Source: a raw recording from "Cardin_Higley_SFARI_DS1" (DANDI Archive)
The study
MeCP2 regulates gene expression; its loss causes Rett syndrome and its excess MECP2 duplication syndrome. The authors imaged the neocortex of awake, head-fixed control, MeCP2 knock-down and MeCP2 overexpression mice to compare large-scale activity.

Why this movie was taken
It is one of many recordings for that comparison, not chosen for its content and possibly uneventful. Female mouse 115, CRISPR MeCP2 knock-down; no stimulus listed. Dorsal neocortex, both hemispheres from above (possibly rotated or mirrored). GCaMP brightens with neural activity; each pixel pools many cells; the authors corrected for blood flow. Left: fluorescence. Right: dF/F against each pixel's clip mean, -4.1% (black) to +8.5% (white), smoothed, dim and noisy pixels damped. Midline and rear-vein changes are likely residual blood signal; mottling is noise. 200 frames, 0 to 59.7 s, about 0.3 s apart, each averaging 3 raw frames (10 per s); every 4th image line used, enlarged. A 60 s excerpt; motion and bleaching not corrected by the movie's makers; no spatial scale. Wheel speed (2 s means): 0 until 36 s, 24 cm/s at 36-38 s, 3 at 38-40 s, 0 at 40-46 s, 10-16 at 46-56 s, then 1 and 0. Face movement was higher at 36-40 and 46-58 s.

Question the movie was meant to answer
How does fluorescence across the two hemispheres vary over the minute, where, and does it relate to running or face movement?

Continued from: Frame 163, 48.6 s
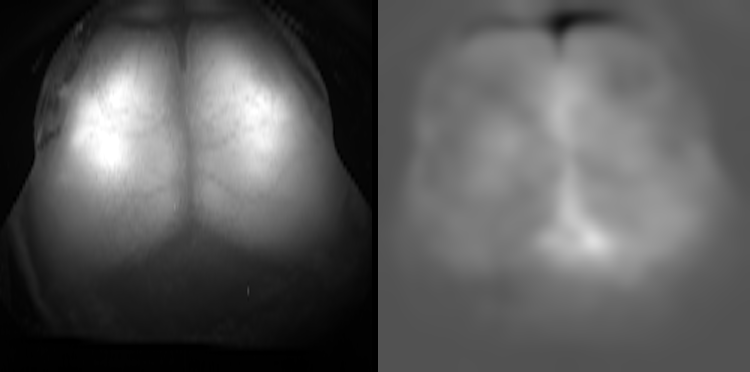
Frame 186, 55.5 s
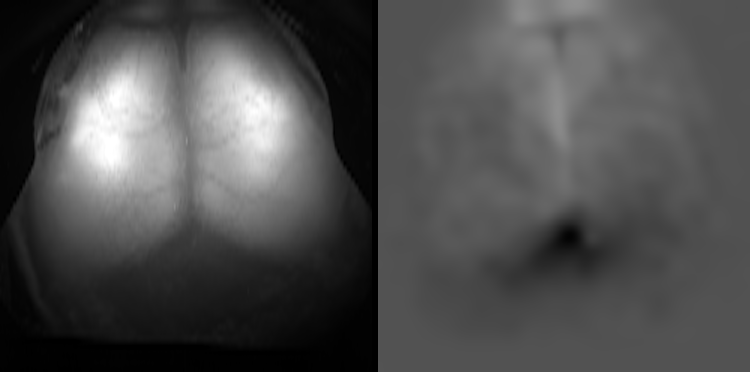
Cortical activity probably stays raised through most of the run and pulses as it declines. Averaged over the hemispheres, the signal rebounds to about 4% at 49.5 s and about 3% at 52.2 s, with further peaks of about 2.5% at 53.4 and 54.9 s, separated by dips to 1-2%. Only in the last 0.6 s does it fall to about its average, at 55.5 s. The wheel averages 13 cm/s over 54-56 s and almost nothing in the next bin, so this final drop may coincide with the mouse slowing. Repeated arousal or limb-feedback volleys could cause the pulses, but the sinus brightens and fades with them, so blood probably contributes. Better neural evidence is the pair of areas midway along the hemispheres, again slightly raised at 51.0 s, perhaps limb sensorimotor cortex.

The confluence drops from about 8% above average at 54.9 s to about 3% below, and nearly 4% at its centre, by 55.5 s, after a brief dip to near average at 54.0 s; the sinus falls with it from 7% to 2%. This ends the venous excess that had lasted since about 30 s. The surface vessels do not shift sideways during these steps, so a change in venous pressure, filling or oxygenation as the running posture ends is likelier than lateral displacement, and posterior neurons need not have fallen silent.

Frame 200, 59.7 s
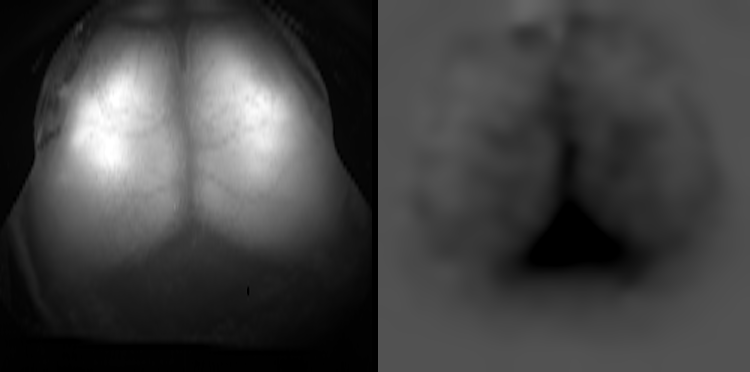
As the mouse stops running, the cortex returns to a low state like that of the first half minute, but not smoothly. Paired middle-lateral areas dip about 0.5% below average by 56.1 s, then both hemispheres rebound to about 1% above average at 57.0 s with the wheel almost still and the face still active, perhaps a brief arousal-linked burst. Middle and rear cortex falls below average by 57.9 s, reaches about 2-3% down by 59.1 s, then recovers slightly. At 59.7 s the rear beside the confluence lies lowest, about 2-2.5% down, middle-lateral areas 1-2% and frontolateral cortex within 1%. Falling arousal and the loss of limb feedback could quiet neurons broadly, although undercorrected blood could do the same.

The confluence deficit nearly vanishes at 57.0 s, then returns deeper than 4% and spreads up the sinus as the hemispheres dim, so blood probably contributes to both swings, most of all in the rear cortex nearest the veins. The raised front midline mostly fades while the rear deficit grows, and the surface vessels do not shift sideways, which favours altered venous filling or oxygenation. After the first run this venous signal stayed high, so stopping alone does not explain it.

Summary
Neurons in the dorsal neocortex load GCaMP with calcium when they fire, and callosal, thalamic and neuromodulatory inputs usually coordinate the two hemispheres. In this mouse, activity was broad and roughly mirror-symmetric, with residual blood signal superimposed; the surface vessels did not shift sideways enough to explain it. From 0 to 29 s the resting cortex mostly lay 0-3% below its average, with brief middle-and-rear rises at 6.0, 7.5, 17.7 and 24.0 s. At 29.4 s, still at rest, middle and rear cortex jumped to 4-6.5% and decayed within about 0.6 s, longest posterolaterally. Afterwards cortex settled about 1.5-2% higher than before. A rise at 35.7 s led into the largest surge, at 36.3 s around running onset. Paired areas midway along the hemispheres, perhaps limb sensorimotor cortex, reached 7-8% and halved by 37.8 s. The second run brought a 5-6% rise by 47.7 s, then a pulsing decline that stayed above the resting level until about 55 s. By 59 s the cortex was low again. The large veins changed from deficit to excess near 30 s and back by 55.5 s.

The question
The movie answers this partly. Fluorescence varies mainly as shared bilateral swings, strongest in middle and rear cortex and weaker frontolaterally. It relates to running: two-second averages of cortex and wheel speed correlate at about 0.84, both runs begin with a surge, and the signal stays raised through most of the second run while it declines. The paired middle-lateral areas rise more than the rest during running, as they also do in a control mouse from the same study and as paw cortex does in other work (PMC10592480), so this layout is not peculiar to the knock-down. Running is not required: 29.4 s is a burst at rest. Face movement correlates almost as well (0.78) but rises with running, so this clip cannot separate the two. The sinus follows lateral cortex with no measurable lag (correlation 0.95), so blood signal limits any amplitude, and two episodes with two-second wheel averages prevent firm timing. One knock-down mouse cannot show an effect of MeCP2.

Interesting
1. At 29.4-30.0 s, posterior cortex burst without running, halving in about 0.35-0.45 s while the midline signal halved in about 0.2 s. This could be spontaneous visual-network or arousal activity, or a startle. I am moderately confident that it is partly neural. Pupil and body video, electrophysiology and a calcium-independent reference channel could test this.

2. After the burst, the resting level of cortex and veins stayed stepped up for about 25 s, across a rest, a run and another rest. This could be a lasting change in arousal, or a shift in blood signal that reaches the cortex. I am confident of the step, but unsure how much is neural. Pupil size and multiwavelength haemoglobin imaging would help.

3. The confluence reversed from about 8% above to 3% below average within 0.6 s near 55 s, without a sideways shift of the vessels. This could be a change in venous pressure or filling as the run ended. I am confident of the reversal, but unsure of its cause, since a change in height or focus was not measured. Haemoglobin imaging, focus tracking and blood-pressure recording could separate these.

